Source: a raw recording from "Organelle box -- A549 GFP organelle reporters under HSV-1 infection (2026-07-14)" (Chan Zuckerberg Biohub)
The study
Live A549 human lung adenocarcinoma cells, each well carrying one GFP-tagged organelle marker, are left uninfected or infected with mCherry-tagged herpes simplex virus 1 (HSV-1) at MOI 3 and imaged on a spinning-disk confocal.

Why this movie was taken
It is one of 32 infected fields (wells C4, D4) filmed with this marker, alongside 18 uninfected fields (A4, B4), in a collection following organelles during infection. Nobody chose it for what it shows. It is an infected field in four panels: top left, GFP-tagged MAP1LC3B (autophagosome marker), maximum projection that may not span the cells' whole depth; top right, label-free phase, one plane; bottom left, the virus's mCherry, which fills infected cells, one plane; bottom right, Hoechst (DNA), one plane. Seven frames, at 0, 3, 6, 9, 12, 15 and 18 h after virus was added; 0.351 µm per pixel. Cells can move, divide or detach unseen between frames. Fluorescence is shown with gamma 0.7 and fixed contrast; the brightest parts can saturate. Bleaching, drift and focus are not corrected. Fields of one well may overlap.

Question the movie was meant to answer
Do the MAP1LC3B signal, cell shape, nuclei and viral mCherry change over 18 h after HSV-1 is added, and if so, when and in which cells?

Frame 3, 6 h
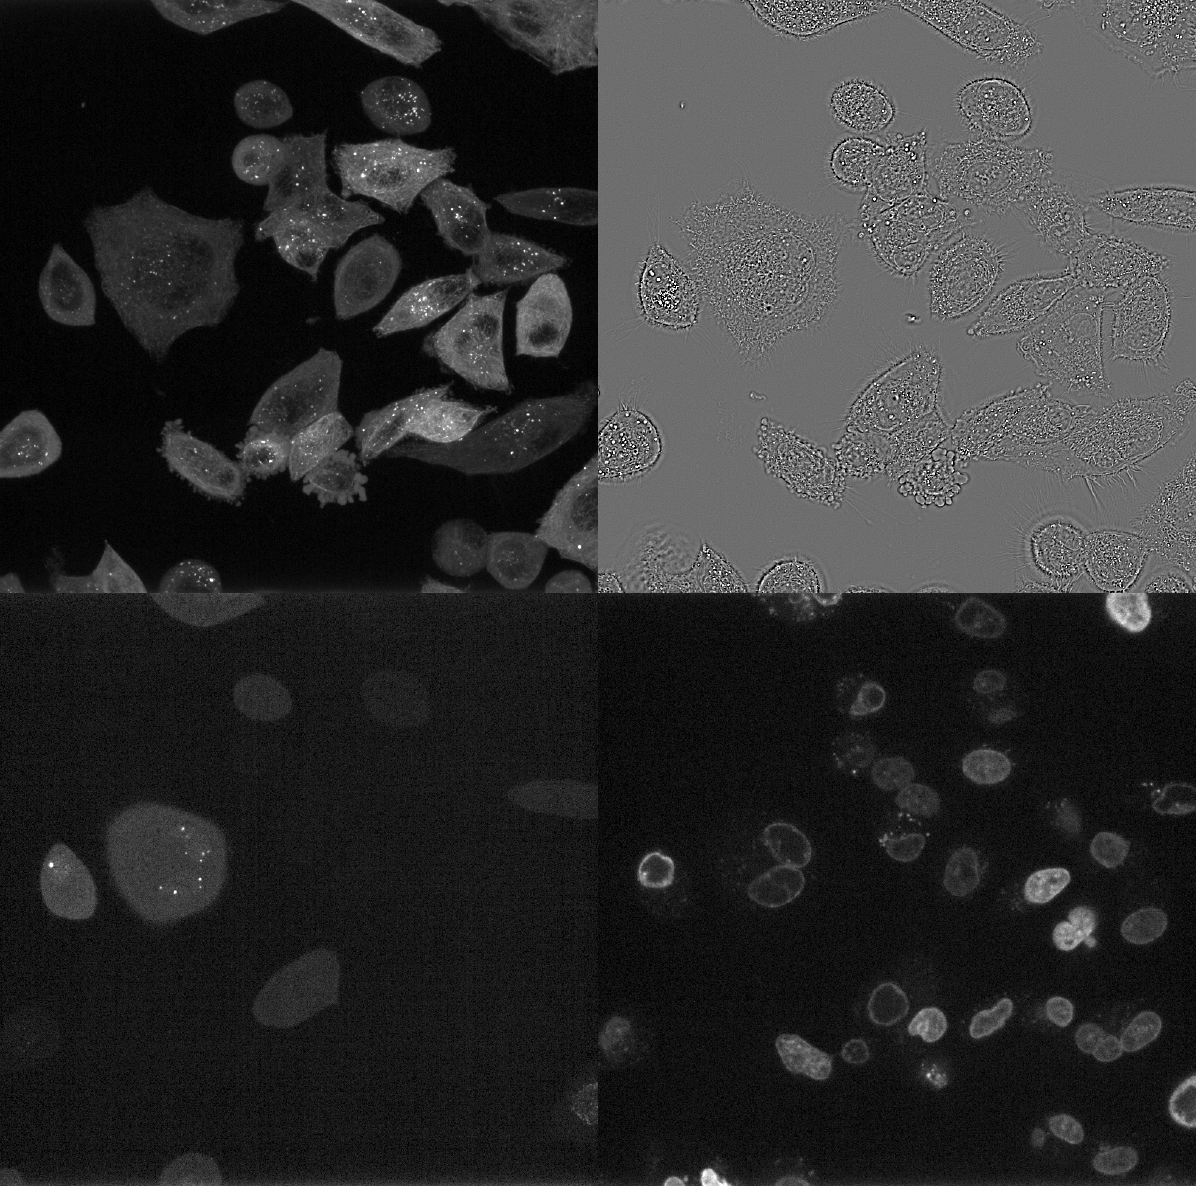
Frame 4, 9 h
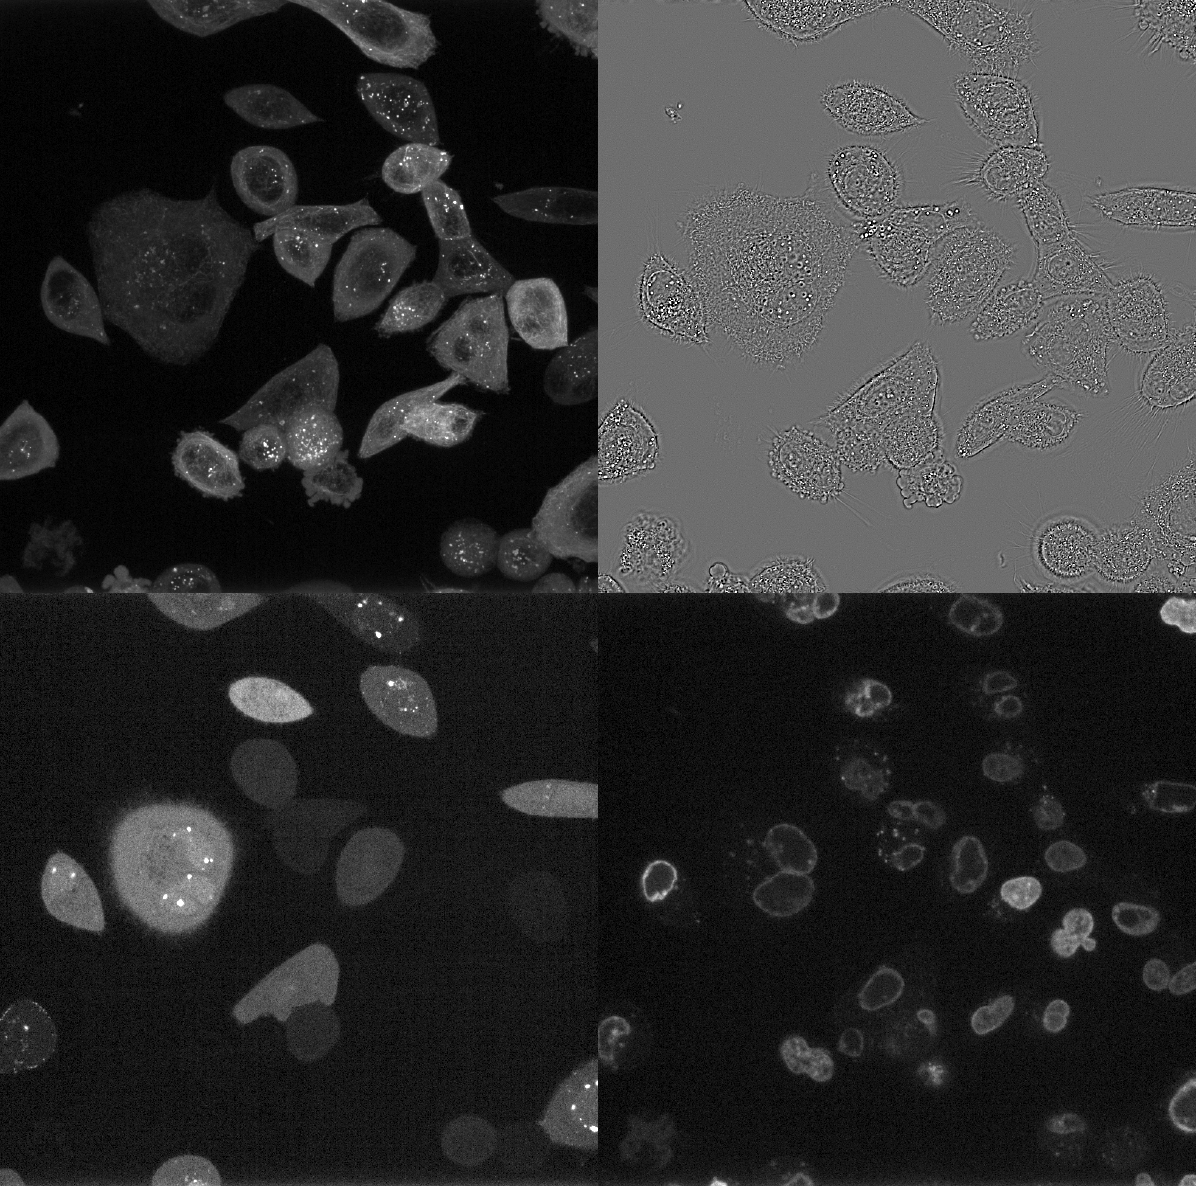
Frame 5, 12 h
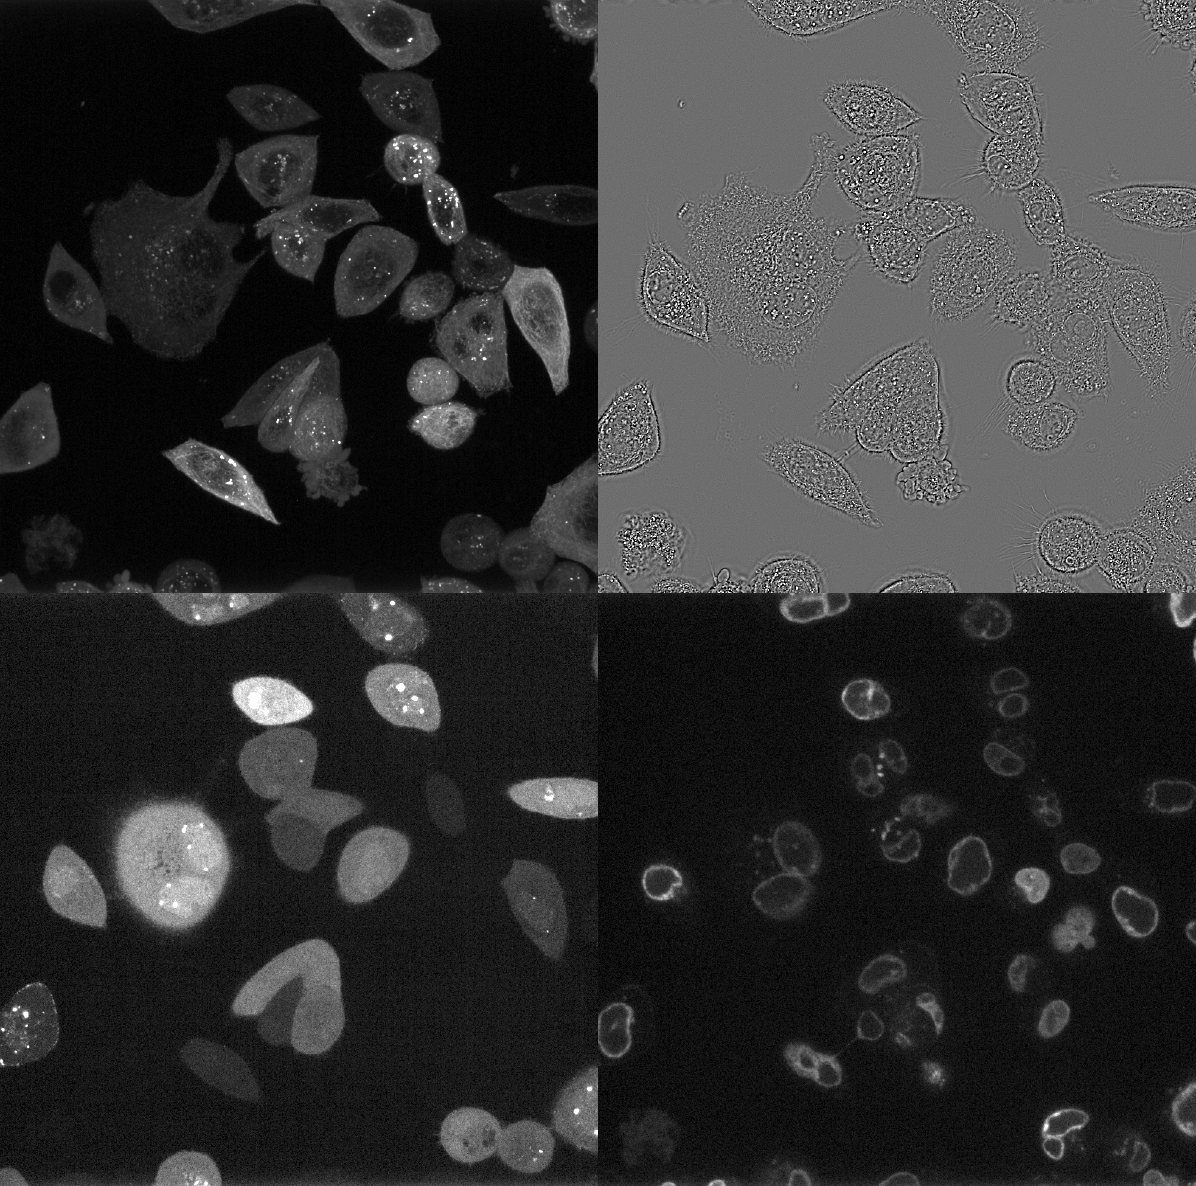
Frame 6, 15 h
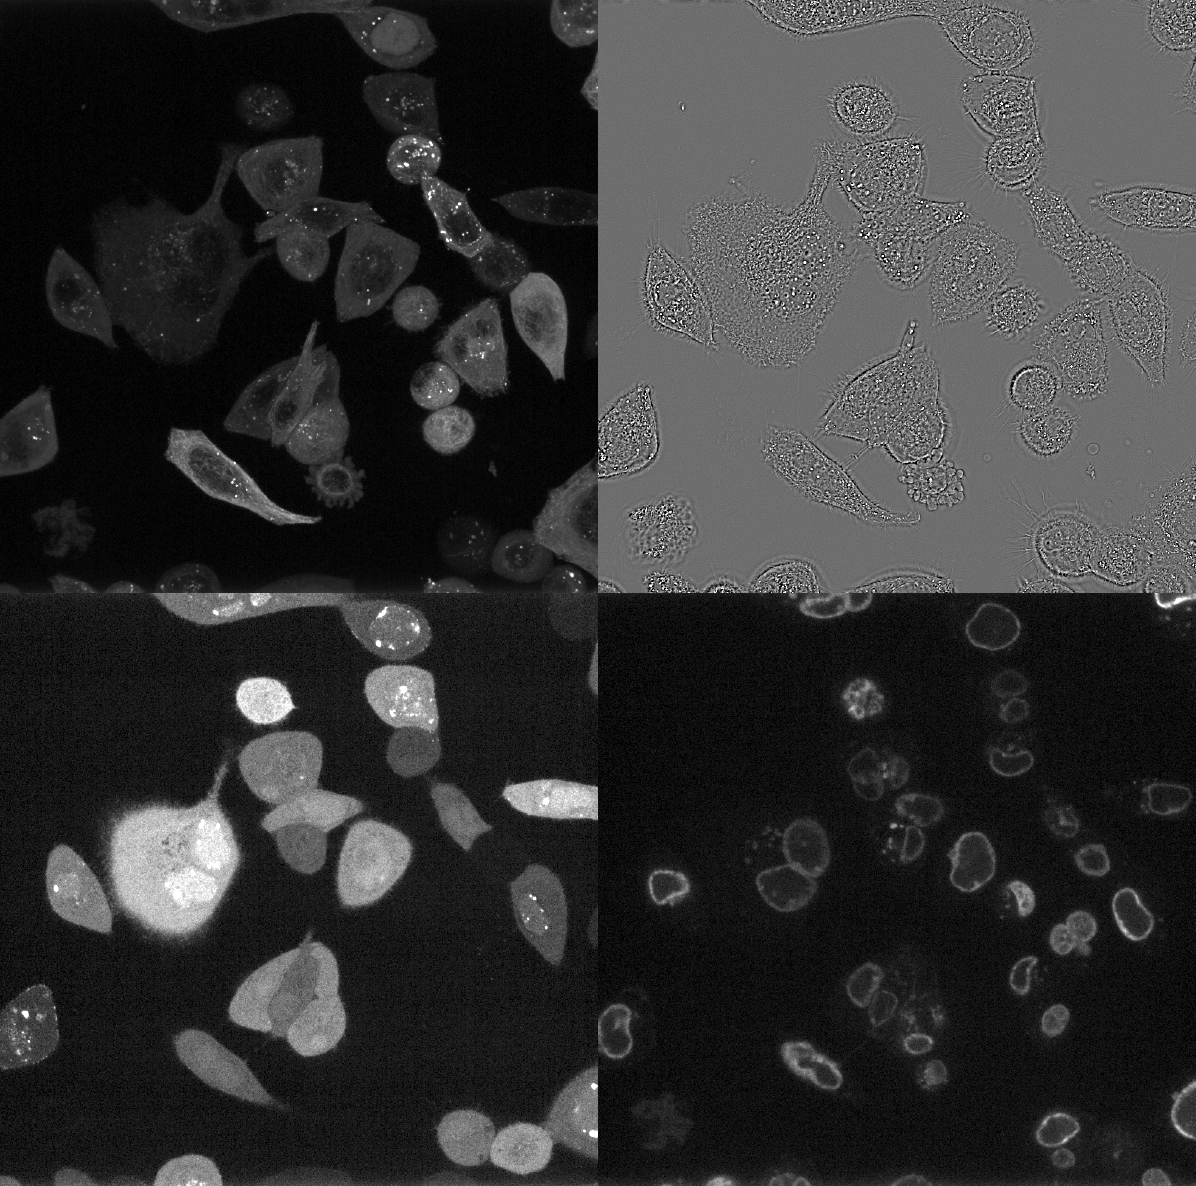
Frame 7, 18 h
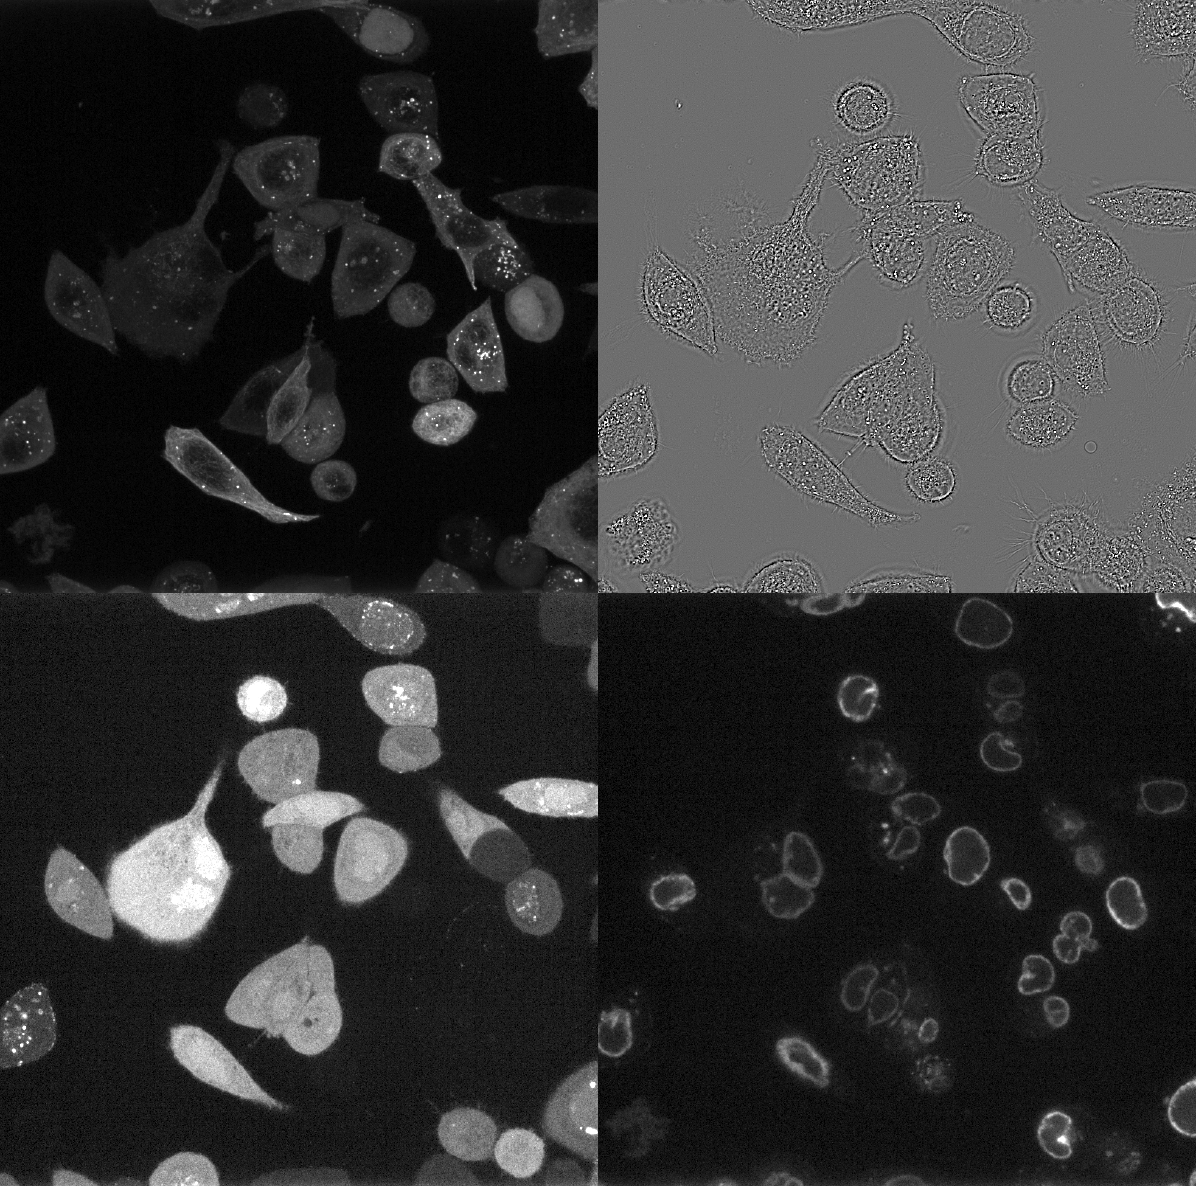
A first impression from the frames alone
MAP1LC3B-GFP shifts from cytoplasm to nucleus in a few infected cells. Seen: in the top cell, GFP over the nucleus rises from about a third of cytoplasmic level at 12 h to nearly twice at 15 h and above three times at 18 h, while cytoplasmic GFP falls. Two more mCherry-positive cells follow at 18 h, one of them flat, so rounding alone is an unlikely cause. Bleed-through of mCherry is also unlikely: the binucleate cell has among the strongest reporter signals over its nuclei but no comparable GFP rise. Known: LC3 can shuttle and occupy nuclei, and HSV-1 remodels the nuclear envelope. Inference: late infection may open or alter the nuclear barrier, or create nuclear binding sites, in only a subset of cells. Loss of LC3 from the cytoplasm could also help explain the late fall in puncta.

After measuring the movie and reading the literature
Autophagy marker enters some herpes-infected cell nuclei
Late in herpes simplex virus infection, 4 of about 92 infected lung cells went, within one three-hour interval, from keeping the tagged autophagy protein LC3 largely out of the nucleus to holding as much or more of it inside as outside.

What cannot be decided comes first: there is no z-stack, free-GFP or transport-reporter control here, so location rests on a projection and mechanism is untested.

LC3B marks autophagosomes. In uninfected A549 cells the GFP-tagged protein is dimmer over the nucleus than in cytoplasm (median N/C 0.31-0.51). In the main movie three infected cells change. The top cell goes 0.30, 1.89, 4.89 at 12, 15 and 18 h; the tapered cell 0.44 to 1.84 from 15 to 18 h; the flat cell only 0.45 to about 1.2-1.4, near parity. So two of three clearly accumulate LC3-GFP. In those two the GFP step meets the Hoechst rim. Summed GFP of the top cell also falls by a third, so this is partly loss.

Could the projection make it? Cytoplasm above the nucleus could brighten it, but would not yield a smooth filled shape ending at the rim while cytoplasm dims. mCherry N/C stays flat as the tapered and flat cells switch (1.51 to 1.41; 1.36 to 1.27), against a shape change alone. Bleed-through fails on the binucleate cell. Still, mCherry is one plane and GFP a maximum, so their ratios are not strictly comparable.

How general is it? One border cell in C_4_2 also switches. That makes 4 of about 92 mCherry-positive segments: 3/25 and 1/20 in well C4, 0/30 and 0/17 in well D4. D4 movies have one frame fewer. Twelve other segments over 1.2 were rejected by eye. No uninfected candidate appeared in 474 measurements from two fields. Against infection specificity, three D4 cells were already nuclear-rich at the first frame, and one stayed so without mCherry. What was seen only in infected cells is the switch.

Why? mCherry is slightly nuclear before the switch and in non-switching cells, where GFP stays out. Release of LC3 from cytoplasmic sites, with entry and its ordinary nuclear retention, about 1.8-fold in COS-7, could account for most cells; HSV-1 dilates pores at this stage in Vero cells. The tapered cell loses its fibrous GFP pattern as it switches, which is compatible but not a test. Cleaved GFP and altered transport remain open. A new LC3-specific mechanism is not required.

No paper comes with the record. The nearest report saw no nuclear GFP-LC3 in HSV-1 infection at 6 h in HOG cells. What is left as new is a late, rare, same-cell switch; limited open-access searches found no report. The archive's 3D stacks and free GFP would decide.

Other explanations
1. General barrier loss for any protein: 0.3, overlapping the leading account. For: wild-type HSV-1 dilates nuclear pores up to 400 nm at 16 h (PMC6584977). Against as sole cause: equilibration predicts about 1 or the mCherry-like 1.2-1.5; tapered 1.84 and top 4.89 exceed this. The flat cell (1.18-1.43) does fit it fully.
2. GFP cleaved from LC3: 0.15. For: smooth signal, falling total. Against: should resemble mCherry, exceeded in two to three cells. Not excluded.
3. LC3-specific import, blocked export or new binding: 0.15. For: accumulation above mCherry in the top and tapered cells. No transport reporter; literature on leptomycin conflicts.
4. Cytoplasm above the nucleus, or rounding: 0.05. Against: rim-coincident edge, flat mCherry ratio, top cell not rounded. The tapered cell does round at 18 h.
5. Bleed-through: below 0.02.
6. Cell-to-cell variation independent of infection: 0.15. For: three nuclear-rich D4 cells before any mCherry; one stays mCherry-negative at N/C 1.3-1.7 over all 6 frames. Against: these were never seen to switch in; two of them fell towards parity.

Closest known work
Nearest: PMC12294389 (opened): HSV-1-infected HOG cells, no GFP-LC3 signal in nuclei at 6 h, MOI 40. Same virus and protein; other cell line, fixed, early. Left as new: a late (15-18 h), same-cell change in 4/92 live A549 segments; no direct contradiction.
PMC2843706 (opened): soluble EGFP-LC3 about 1.8-fold nuclear in COS-7, slow exchange. Same endpoint; no infection.
PMC6584977 (opened): HSV-1 nuclear-pore dilation and envelope impairment in Vero cells, 12-16 h. Candidate cause, similar timing; EM, no LC3.
PMC13622259 (opened; preprint): leptomycin B and stretch raise nuclear LC3 in trabecular meshwork cells. Same redistribution; no virus.
PMC9655901, PMC6401484, PMC5378911: abstracts only.

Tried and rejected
Automatic nuclear/ring ratio: noisy in infected fields, with false ratios above 1.5 from rounded and blebbing cells. Sectorwise edge test: top cell ranked first of all movies, but the flat and border cells were missed; it also found the nuclear-rich D4 cells before infection showed. mCherry-gated count: 15 interior segments exceed 1.2; only the top, tapered and border cells were accepted, 12 rejected by eye as rounded cells, overlaps, puncta, poor masks or baseline-type cells, and the flat cell fell below the cut at 1.18. The 4/92 is thus partly a visual judgement; one rejected D4 cell (1.22) was already nuclear-rich in earlier frames. Registration test: informative in the main movie, uninformative in the confluent control. The link to falling puncta was not tested.

